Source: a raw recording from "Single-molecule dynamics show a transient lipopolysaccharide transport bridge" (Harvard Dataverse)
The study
The authors film single dye-labelled subunits (LptA, B, C, D or E) of the machine that carries LPS from the inner to the outer membrane of bacteria (inferred to be live Escherichia coli). The collection covers different labelled subunits, induction of LptC variants or a fusion, and LpxC inhibition, with controls.

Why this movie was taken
It is one of several recordings of labelled LptB in cells carrying arabinose-inducible extra wild-type LptC, here induced; uninduced cells are the control. Grey spots are LptB, the cytoplasmic ATPase of the inner-membrane complex (tag and dye unknown). Cell outlines are not shown. TIRF lights only the cell side next to the coverslip. 150 frames about 0.1 s apart, 0 to 15.2 s, are the start of a 51 s recording; no stimulus is recorded. The crop is 30.7 µm wide (0.080 µm per pixel), smoothed, background-subtracted, with fixed contrast and no bleach or drift correction. Spots can vanish by bleaching, blinking or leaving the lit zone; some may be dye on the glass. Brightness and spot counts cannot be compared between movies.

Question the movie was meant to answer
How do single LptB spots behave over time in cells making extra LptC?

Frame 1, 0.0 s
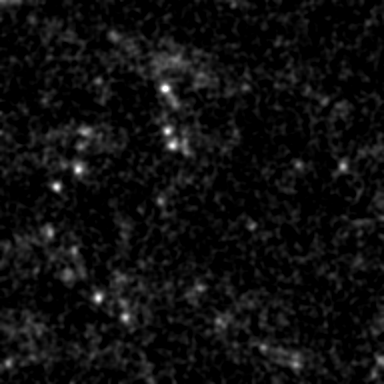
The system is the lipopolysaccharide (LPS) export machine of a Gram-negative cell. From other work, two LptB ATPases sit on the cytoplasmic face of the inner membrane, bound to LptF and LptG. Their ATP cycle pulls LPS out of the membrane and passes it to LptC, then along periplasmic LptA to LptD and LptE in the outer membrane. A complete bridge should tether the complex to the slow-moving outer membrane, whereas an unbridged LptB2FG should diffuse within the inner membrane. LptB motion is therefore an indirect readout of bridge state. These cells make extra LptC, which could fill complexes that lack it or, as free LptC, compete for LptA, so the recording probes whether LptC supply changes how long LptB stays put.

At this moment LptB appears as about ten bright, compact spots among dimmer ones, some only a micrometre or so apart, probably within one cell or neighbouring cells. Compact spots suggest molecules that moved little during the exposure, as bridged complexes would, but dye stuck to glass would look the same. The fainter hazy patches could be faster LptB, molecules deeper in the TIRF field, or cell autofluorescence. A single frame cannot separate these; persistence and displacement over the next seconds will.

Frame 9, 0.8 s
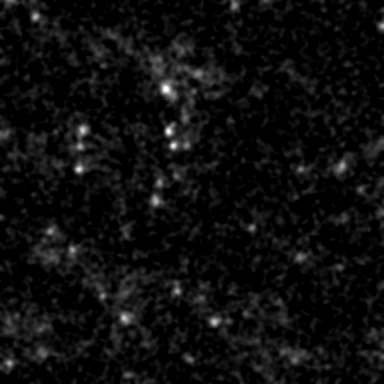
LptB is splitting into long-lived, slow molecules and short-lived ones. The top spot of the central group, the pair below it and the left-hand column of three remain near their starting places for 0.8 s. A freely diffusing inner-membrane complex at about 0.1 µm²/s, a plausible value for a large assembly, would typically wander about 0.5 µm in that time, so restraint is likely. A bridge to the outer membrane would do this, as would dye on glass. The pair's spacing changes by about 0.3 µm and its upper member nearly disappears once before returning, which suggests blinking and perhaps slight local motion.

Near the column, one bright LptB fades and is lost within about 0.4 s, probably by bleaching or escape. Elsewhere, three LptB 3–4 µm apart along a faint band brighten in turn at 0.1, 0.3 and 0.4 s. Each site already carried a weak signal at 0.0 s, so these are different molecules brightening in place, not one complex travelling or newly settling. LptC's effect cannot be judged without the control.

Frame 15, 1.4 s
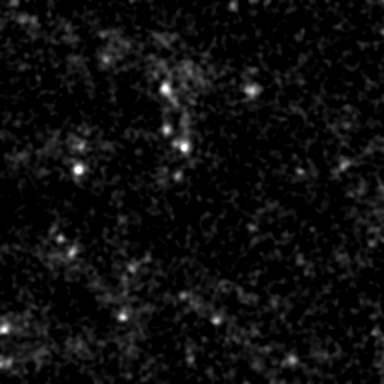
A held population of LptB is now easier to recognise, because signal is being lost much faster than position. The top LptB of the central group barely shifts over another 0.6 s. The lowest of the left-hand column dims almost to background near 1.1 s, then recovers to full brightness by 1.4 s within about 0.1 µm of its old place. That fits one blinking, immobile molecule, in a bridged complex or on glass, though brief movement in depth is possible.

Below the central pair, the lower LptB fades as a neighbour about 1 µm away brightens. Both are visible together at 0.9–1.0 s, so this is two molecules rather than one hopping. The column's top LptB drops out by 1.0 s without a visible track, probably bleaching, so its disappearance does not show bridge release. A broad LptB spot appearing at 1.4 s to the right of the group could be a molecule still moving.

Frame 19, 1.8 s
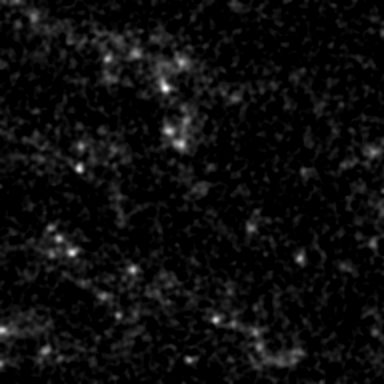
LptB stays mostly held, but one molecule of the central pair wanders slightly. The pair's spacing shrinks from about 2.0 to 1.5 µm, mainly because the lower LptB shifts about 0.35 µm toward the upper one. The top LptB of the group barely moves, so stage drift cannot explain this. The shift does not separate bridged from unbridged LptB: in other E. coli cells the outer-membrane transporter FepA stays within a radius of about 0.18 µm and the inner-membrane protein TonB within about 0.27 µm (PMC5147803), and either region would allow it. The LptB also dims and broadens, and a faint neighbour beside it at 1.4 s could have pulled the apparent centre.

The LptB I suggested might be moving, to the right of the group, is more likely two molecules: at 1.5 s a weak spot already lies 1.2 µm away, exactly where the bright one sits at 1.6–1.7 s before fading. A fast jump during exposure remains possible. The curved streak at 1.8 s, several micrometres long, is too extended for one membrane complex in 0.1 s and probably combines several molecules or cell haze.

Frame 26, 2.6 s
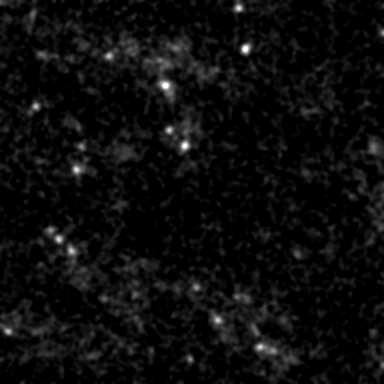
The lower LptB of the central pair returns to its earlier place, as a held molecule would. It smears over about 1 µm at 1.9 s, then becomes a compact spot and stays within roughly 0.15 µm from 2.2 to 2.6 s, about 0.1 µm from where it sat at 1.2 s. Its partner and the top LptB barely shift, so drift is not the cause. A brief excursion on a flexible tether, or a mobile LptB passing a fixed one, would look like this. Because it comes back to its own site, nothing here requires a newly completed bridge, and unbridged diffusion is less likely.

A faint tail extends from the top LptB at 2.4 s while its core stays put, possibly a second, faster molecule nearby. The diagonal row of three to the lower left persists throughout.

A bright LptB upper right of the group brightens abruptly at 2.1 s with no visible approach, over a weak spot already there at 1.9 s. Recovery from a dark state or dye on glass fits better than lateral recruitment.

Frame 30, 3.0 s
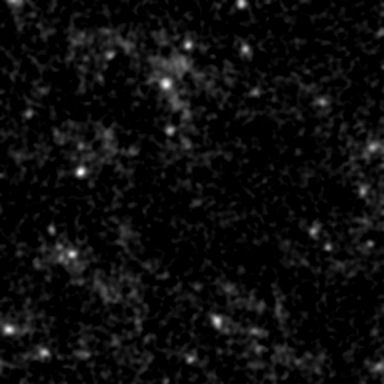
One LptB shifts within its surroundings, but this looks more like a confined excursion than free travel. The brighter of the two molecules left of the central group moves the same way by about 0.5 µm from 2.7 to 3.0 s, while staying compact and bright. It ends only about 0.2–0.3 µm from where it sat at 1.7–1.8 s, so part of the shift reverses an earlier displacement. Its dimmer neighbour, under 2 µm away, holds still, so drift cannot explain this. A flexible tether, slow motion of an unbridged LptB2FG in a small region, or signal passing between two overlapping molecules could all fit.

The lower LptB of the central pair dims at 2.7–2.8 s, partly recovers at 2.9 s within about 0.15 µm of its old site, then fades. That supports restraint plus blinking rather than release. The diagonal row's middle LptB also sinks into haze without leaving a track, while the lower one persists.

Two LptB appear near the right side at 2.8 s and stay in place through 3.0 s. Neither visibly approached, so fluorescence recovery is as plausible as recruitment.

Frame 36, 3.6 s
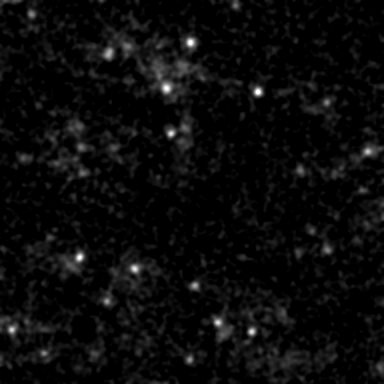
One LptB stops shifting as another moves, so restraint may loosen briefly without being lost for long. The molecule that shifted left of the central group stays within about 0.15 µm from 3.0 to 3.4 s, then fades in place, which fits a local excursion or an overlap of two molecules better than ongoing diffusion.

A bright LptB farther below it holds still until 3.4 s, then moves about 0.6 µm by 3.6 s while remaining bright and compact. This is among the largest displacements so far. Loss of a bridge could allow it, as could a step within a confined region of membrane, and a second molecule emerging from the nearby haze could mimic it.

The central group's bright LptB creeps about 0.35 µm and the one below about 0.2 µm the same way, while the one above moves slightly the opposite way. Slow membrane motion or slight cell movement is possible, but whole-field drift is not.

To the right, a weak LptB brightens by 3.2 s and stays put, suggesting recovery from a dim state rather than capture.

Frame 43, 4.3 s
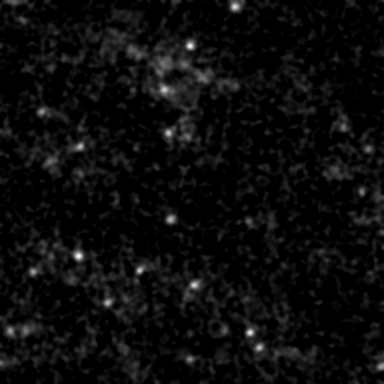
Held LptB dominates this interval, with molecules changing brightness much more than position. The central group's three LptB end within about 0.3 µm of where they began 0.7 s earlier and move different ways, so the recent creep has not carried the group along and looks more like local jitter than release. The middle one shines until 4.2 s and then dims sharply in place, perhaps blinking.

Lower down, two neighbouring LptB fade near 4.1 s and return by 4.3 s. One comes back within about 0.1 µm of its site, the other after a slow drift totalling about 0.4 µm, so the second may be more loosely restrained. A third nearby stays bright, arguing against a focus change.

The bright LptB to the right of the group dims over about 0.3 s and is gone by 3.9 s without a track, probably by bleaching or blinking. A new LptB appears by 4.2 s beside another low in the field, and one below the group at 4.3 s, where a faint signal flickered at 3.9 s. Dark-state recovery is plausible; bridging and glass-bound dye remain indistinguishable.

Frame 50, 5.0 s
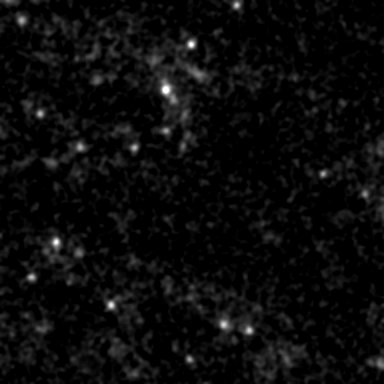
LptB remains mostly held, and molecules that go dark now return at the same sites. The middle LptB of the central group, which had dimmed, recovers and is strongest from 4.8 s, within about 0.15 µm of its old place. This supports blinking rather than bridge release. Since each complex carries two LptB copies, a second dye on the same complex could add to that brightness. Left of the group, another LptB flickers from 4.7 s at an almost fixed point.

Near the lower left, a bright LptB vanishes between 4.5 and 4.7 s, then a weaker signal returns at its site while another brightens about 2 µm away. Both are visible at 4.9 s, so this is two molecules, not a jump. Their dimmer neighbour slides about 0.5 µm, mostly after 4.7 s, without matching movement nearby, so it may be loosely tethered.

Lower down, one LptB stays put until 4.9 s and is gone at 5.0 s, probably by bleaching or blinking. Glass-bound dye still cannot be excluded.

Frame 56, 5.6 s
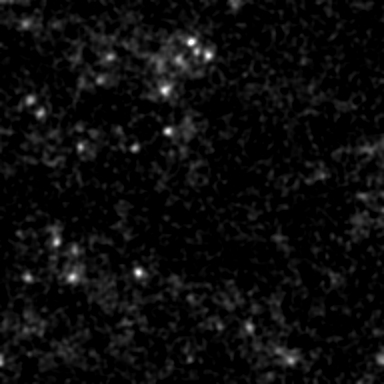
LptB signals keep switching on and off at nearly fixed sites, so brightness rather than position still drives most of the change. Beside the top LptB of the central group, a new molecule appears at 5.3 s about 1.4 µm away and stays within roughly 0.1 µm through 5.6 s. No approach is visible, so dark-state recovery is favoured, although fast diffusion followed by capture into a bridge could be missed. The group's middle LptB dims sharply at 5.5 s and partly recovers in place, again like blinking.

Lower left, one LptB vanishes at its site between 5.4 and 5.5 s. Another, about 3.4 µm away, is already visible from 5.2 s, so this is loss plus a separate appearance, not transfer. A third strengthens near a weak signal already present at 5.0 s and shifts about 0.4 µm as it does, so it may be loosely restrained.

In the upper left, an LptB flashes at 5.1 s and another signal is present from 5.2 s, about 1.2 µm away. The second signal lies where an LptB had been lit from about 1.7 to 4.2 s, so two molecules, one of them relighting, explain this better than one mobile complex. No clear bridge release is seen, and immobile dye on glass remains possible.

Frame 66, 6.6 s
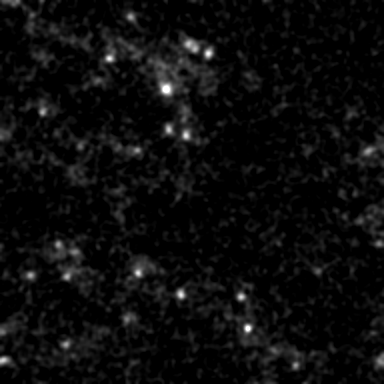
Held LptB still dominates, and the best candidate for a moving molecule becoming held looks more like one relighting. About 1.5 µm beside the lower LptB of the central group, a compact spot emerges from an elongated haze at 6.0 s, is brightest at 6.3 s and stays within about 0.15 µm through 6.6 s. A diffusing LptB2FG gaining a bridge would look like this. However, weak signal was already at this site just before and had also flickered there at 5.1–5.2 s, so a fixed molecule recovering from a dark state over cell haze is likelier.

The group's middle LptB stays bright and almost stationary for the full second, so drift is negligible. Lower left, two LptB about 2 µm apart alternate in brightness, but both are visible at 6.1 and 6.6 s; this is blinking, not hopping.

Lower in the field, two LptB brighten where weak signals already lay, favouring recovery over recruitment. One of the far-left pair is lost by 6.1 s without a track, probably by bleaching.

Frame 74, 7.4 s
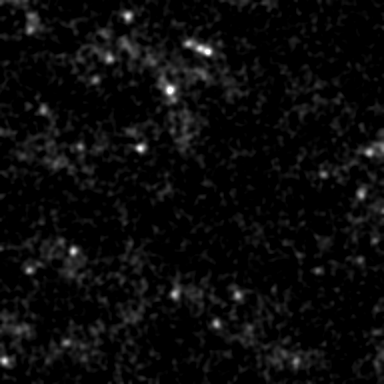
LptB stays mostly held, but a few molecules creep in ways that suggest loose restraint. In the central group, the middle LptB drifts steadily about 0.3 µm over 0.8 s. In the row of three at the top, the central molecule shifts about 0.4 µm between two nearly stationary neighbours. Whole-field drift cannot explain this. A bridge flexing or carried by the outer membrane, or a partly assembled bridge, could, as could overlap between neighbouring spots.

The LptB that lit beside the group's lower molecule at 6.0 s remains near its site until 7.1 s, then disappears with its partner by 7.3 s. Both dim beforehand and leave no track, so bleaching, blinking or local depth change fits better than release.

Lower in the field, one LptB fades in place as another appears 2.5 µm away at 7.4 s. Weak signal remains at the old site, favouring two molecules over a hop. Nearby, another LptB moves about 0.5 µm, mainly after 7.1 s, so it may be loosely tethered or unbridged.

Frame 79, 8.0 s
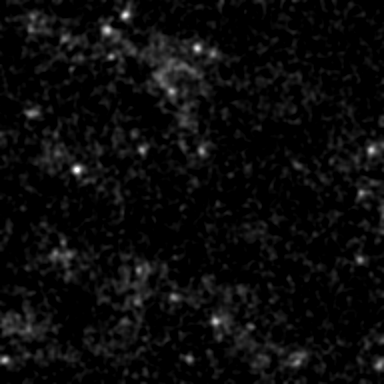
LptB still changes mainly by losing and regaining signal at fixed sites. The central group's middle LptB is bright until 7.7 s, then dims sharply; a streak about 2 µm long covers its site at 7.9 s, but a weak spot is back within about 0.15 µm at 8.0 s. That favours blinking, or bleaching of one of two dyes, against moving haze, rather than bridge release. Below and left of the group, an LptB lit since 4.6 s dims to about half but stays visible within about 0.2 µm.

Two LptB, one on each side of that dimming molecule, emerge weakly at 7.7 s and brighten in place within about 0.1 µm. The left one sits within about 0.1 µm of where the left-hand column's lowest LptB was at the start, dark there since about 3.6 s. Neither visibly approaches, so dark-state recovery is likelier than capture, especially for the left one. A third, near the top, shifts about 0.4 µm between 7.7 and 7.8 s as it brightens, then holds, which could be tethering or overlap of two molecules.

In the row of three, one end LptB is lost by 7.8 s without a track. The opposite end creeps outward about 0.45 µm while the centre stays near its site, suggesting loose restraint. Glass-bound dye still cannot be excluded for the fixed spots.

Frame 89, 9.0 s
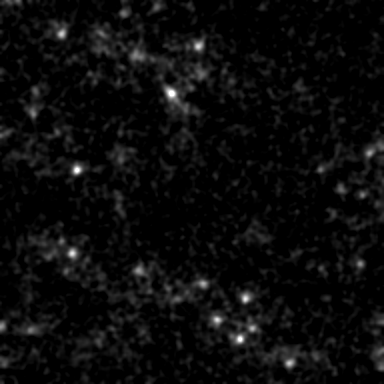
LptB remains largely held, and the middle molecule of the central group now argues against the one-dye bleaching I offered at 8.0 s. It regains strong signal by 9.0 s at its old site, so reversible darkening is likelier. It strays about 0.4 µm by 8.5 s and mostly returns, as a flexible tether would allow, although its elongated shape at 8.3 s could mean overlap with a second molecule.

The LptB that relit at the left-hand column's lowest site stays bright and fixed throughout. The molecule that had dimmed beside it recovers to full brightness in place from 8.1 s, then is lost by 8.9 s. The LptB that emerged on its other side at 7.7 s lasts only about a second, creeping about 0.5 µm as it dims. Both losses leave no track, so bleaching or blinking is probable.

Low in the field, LptB gathers into four bright sites within about 3 µm, probably in one cell or two neighbours. One was already held, one brightens over an earlier weak signal, and two appear by 8.7 s and stay fixed. Capture of fast LptB into bridges is possible, but no approach is visible, and dark-state recovery or dye on glass would look the same.

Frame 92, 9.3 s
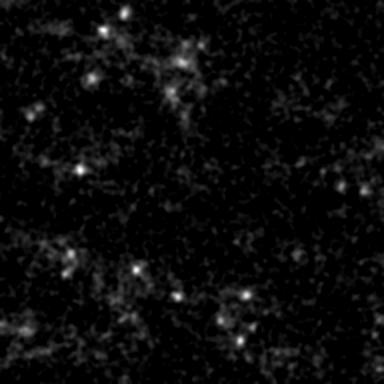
Held LptB still dominates, with brightness changing faster than position. The central group's middle molecule dims sharply after 9.1 s but stays within about 0.1 µm, consistent with its repeated reversible darkening, though whether it recovers again is not yet known. Meanwhile the bright LptB to its lower left creeps about 0.25 µm in one direction, so whole-field drift is not the cause; a flexible or slowly carried bridge could be, but the shift is small.

Between these two and farther up, an LptB appears at 9.1 s and brightens within about 0.1 µm, with no visible approach, so dark-state recovery is at least as likely as capture. Near the top left, one LptB fades as another brightens over 3 µm away, and lower down a second pair about 2.3 µm apart does the same. Both members of each pair are visible at 9.1 s, so neither exchange is a hop.

Of the low cluster's four sites, two stay bright and fixed; another dims and shifts about 0.3 µm, too little to show release.

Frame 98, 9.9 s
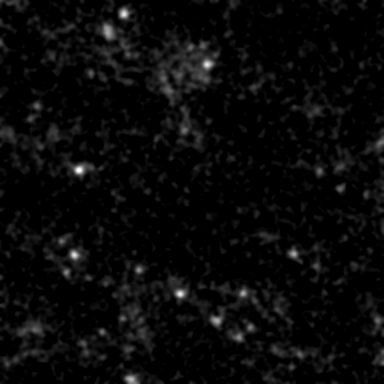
LptB remains mostly held, and the clearest change is a molecule settling, or lighting up, beside a diffuse patch. In the upper cell region, two compact LptB signals at 9.3 s lose definition; the lower flickers at its site until 9.6 s, then is lost. At the patch's edge, a weak spot visible at 9.7 s brightens through 9.9 s within about 0.1 µm. A fast LptB captured into a bridge would look like this, but so would dark-state recovery, and the persisting haze could be mobile LptB or autofluorescence.

To the lower left, the brightest LptB barely moves for the whole interval. Above it, another stays put until 9.8 s, then drops sharply in place, favouring bleaching or blinking over release.

The low cluster's four LptB all shift roughly 0.2–0.35 µm the same way while spots elsewhere stay put or shift oppositely. Slight movement of their shared cell could explain this, so such small creeps need not mean loose tethers.

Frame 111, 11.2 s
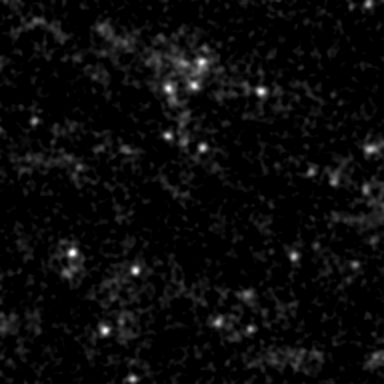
LptB signals gather in the upper haze, and the order of events favours molecules lighting up at fixed sites over recruitment. Beside the patch-edge LptB noted at 9.9 s, a second appears by 10.1 s, nearly vanishes at 10.8 s and returns within about 0.15 µm, as a blinking, held molecule would. An elongated signal at 10.8 s becomes a compact, stationary LptB by 11.0 s. It lies within about 0.3 µm of where the central group's middle LptB faded at 9.2–9.7 s, and weak signal flickers there from 10.2 s, so that molecule relighting is likelier than capture into a bridge. Below, two more emerge: one holds its position, while the other shifts about 0.3 µm close to where an LptB was lost at 8.8 s.

The patch-edge LptB is less rigidly held: it shifts about 0.4–0.5 µm, mostly after 10.3 s, while its neighbour stays put. Slow motion of an unbridged or loosely tethered complex would fit, and this makes glass-bound dye less likely for this molecule, though overlap remains possible.

To the lower left, the bright LptB drops sharply in place between 10.1 and 10.3 s. A weak signal near its site at 11.2 s hints at blinking rather than bleaching.

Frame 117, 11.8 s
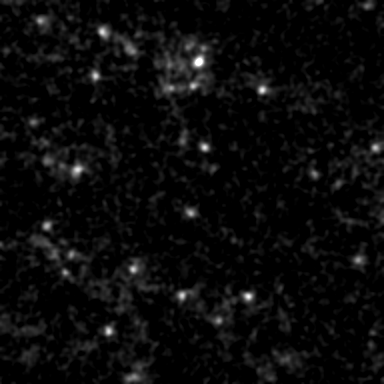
LptB remains mostly held, and one site in the upper haze may now carry two lit dyes. The LptB at its upper edge, slightly elongated at 11.3 s, brightens sharply by 11.4 s and stays bright and compact, ending only about 0.25 µm away. The second LptB copy in the same complex leaving a dark state could do this; so could a neighbour lighting up nearby or brighter emission from one dye. Another LptB in the haze goes dark by 11.4 s and weakly returns at its site by 11.8 s. The LptB to the right drops to about half at 11.5–11.6 s, then recovers in place. Both suggest blinking rather than bridge release.

Toward the left, a brighter LptB emerges from shifting haze by 11.8 s. It lies within about 0.1 µm of the bright lower-left LptB that darkened near 10.3 s, and weak signal flickered there in between, so a held molecule relighting explains it better than capture of a mobile LptB2FG. A separate LptB emerges above it at 11.3–11.4 s and then stays fixed, without a visible approach.

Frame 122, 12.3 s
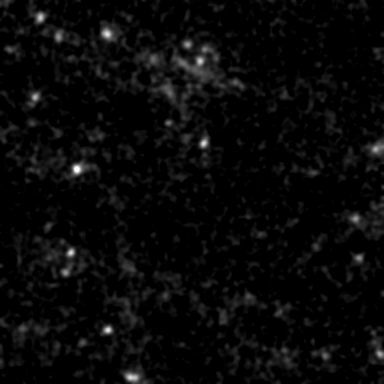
LptB is losing lit molecules faster than it gains them, but they go dark where they sit. Five bright LptB, one to the right of the upper haze, one mid-field and three low down, vanish one after another between 11.9 and 12.3 s without a visible track. A low neighbour stays bright, so defocus is unlikely. Staggered loss favours independent bleaching or blinking over bridge release, though fast escape could be missed. At the right, one LptB dims by 11.9 s and recovers at its site, as blinking would.

The left LptB that relit by 11.8 s shows two lobes at 11.9 s, then strays: its centre lies about 0.4 µm to one side at 12.0 s and is back within about 0.1 µm of its starting place by 12.3 s. A loose tether would allow such an excursion, but the lobes make overlap with a brief second molecule at least as likely. Another, below the haze, creeps about 0.35 µm, perhaps loosely tethered.

The haze's brightest LptB dims in place, so the two-dye suggestion stays possible but untested. The streak joining haze and creeping LptB at 12.1–12.2 s is too long for one membrane complex; several mobile LptB or cell autofluorescence are likelier.

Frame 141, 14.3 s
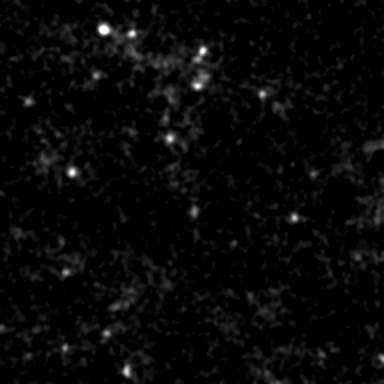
LptB now gives clear evidence of blinking at held sites. To the right of the upper haze, one LptB lights at 12.6 s, is dark by 13.0 s and returns at 14.3 s within about 0.15 µm. Left of the haze, another fades after 13.0 s and returns weakly by 14.0 s, equally close to its old place. Reversible dye darkening explains this better than repeated release and recapture, but glass-bound dye would look the same.

The left LptB blurs at 13.0 s, is almost undetectable at 13.7 s, then returns about 0.2 µm from its 12.6 s position. Over the whole interval it shifts about 0.45 µm, while the brightest LptB at the upper left creeps about 0.5 µm in a different direction. Flexible or slowly carried tethers fit, and for these two glass attachment is less likely, though overlap remains possible.

Below the haze, the LptB that crept earlier holds until 13.3 s, then largely fades. A brighter one lies about 2.8 µm away at 14.0 s while weak signal remains near the old site, favouring two molecules over a hop. The brighter one also occupies a place where an LptB was lit at 10.5–11.3 s, again suggesting a held molecule relighting.

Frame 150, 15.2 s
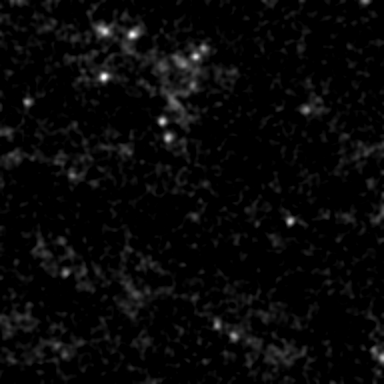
LptB ends this stretch mostly held, with one molecule moving more freely before it settles. Left of the upper haze, an LptB drifts steadily about 0.6 µm in one direction by 14.9 s, then stays within about 0.2 µm. Nearby LptB do not follow, so drift is excluded; slow, loosely tethered motion ending in restraint fits, and dye on glass is unlikely here. At the far right, another shifts about 0.4 µm.

Below the haze, a weak LptB strengthens about 1.5 µm from a steadier neighbour and creeps about 0.4 µm, with no visible approach, so dark-state recovery of a loosely held molecule is likelier than capture. At the haze's top, one LptB fades as another brightens about 0.8 µm away; both are visible at 14.7–15.1 s, so this is not a hop. The brightest upper-left LptB drops sharply in place after 14.8 s, perhaps one of two dyes bleaching or blinking.

Across 15 s, long holding outweighs clear release, but extra LptC's contribution needs the uninduced control.

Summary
The LPS exporter uses paired LptB ATPases to drive LPS from the inner membrane through LptC and LptA to LptD/E. From other work, a completed bridge should restrain LptB, while an unbridged LptB2FG should diffuse. Here LptB was mostly held. The top LptB of the central group lay within about 0.4 µm of its site at 0.0, 3.0 and 6.6 s, and the one below it within about 0.25 µm. Tracked LptB typically shifted about 0.2 µm in 1 s, where a freely diffusing complex at an assumed 0.1 µm²/s would wander about 0.6 µm. Most change was in brightness: LptB went dark and relit at its old site (1.1–1.4 s, 12.6–14.3 s), as a blinking dye would. A minority moved: one shifted 0.5 µm, partly reversing an earlier shift (2.7–3.4 s), one moved 0.6 µm and then held at the new place (3.4–4.5 s), and one drifted 0.6 µm before settling (14.3–15.2 s). Bridge formation or release could explain these, but neither was seen directly, and several apparent captures occurred at sites that had been lit before.

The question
The movie answers this partly. In cells making extra LptC, visible LptB is predominantly stationary or creeps by a few tenths of a micrometre, often blinks, and only occasionally moves further. The frames at 0.0, 3.0 and 6.6 s show the holding best; 2.7–3.6 s and 14.3–15.2 s show the exceptions. Holding times are minimum estimates, because bleaching and blinking end most tracks. Fast LptB may be blurred away, so the held fraction is probably overstated, and some fixed spots may be dye on glass. In two uninduced recordings LptB is also mostly held and relights at its old sites. Typical 1 s shifts were about 0.15–0.16 µm there, against 0.19 µm here and 0.18–0.24 µm in two other induced recordings. The ranges overlap and the fields are few, so no effect of extra LptC on holding can be claimed; that needs tracks from many cells.

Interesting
1. LptB sites are reused. About 37% of new appearances (45 of 122) fell within 0.3 µm of a site that had been lit and had gone dark; displaced control positions gave 2–6%. One site toward the left was lit at 0.0–3.4 s, again at 7.7–10.3 s and again from 11.7 s. One long-blinking molecule, glass-bound dye or a preferred export site could explain this. I am confident of the recurrence, not its cause; because uninduced cells show it too, it is not specific to extra LptC. Co-imaging LptD, fixed cells and dye-only glass would separate the explanations.

2. Creeping LptB need not be unbridged. Some molecules creep 0.3–0.6 µm while neighbours stay still. In other E. coli cells, outer-membrane FepA roams a radius of about 0.18 µm and inner-membrane TonB about 0.27 µm (PMC5147803), so either membrane could permit much of this. Slight cell movement adds to it: LptB a few micrometres apart share part of their motion, as in the low cluster (9.3–9.9 s). Partial bridges or flexible tethers remain possible, with low confidence. Tracking with cell outlines, and with bridge-defective LptA or LptC, would test this.

3. The diffuse haze follows cells. Taken over the whole movie it traces fixed, rod-shaped outlines, and the upper patch is where several rods meet, so it is cell-body signal rather than a wandering cloud. It could be a fast LptB pool spread through each cell, or autofluorescence; confidence is low. Unlabelled cells and shorter, strobed exposures would distinguish them.

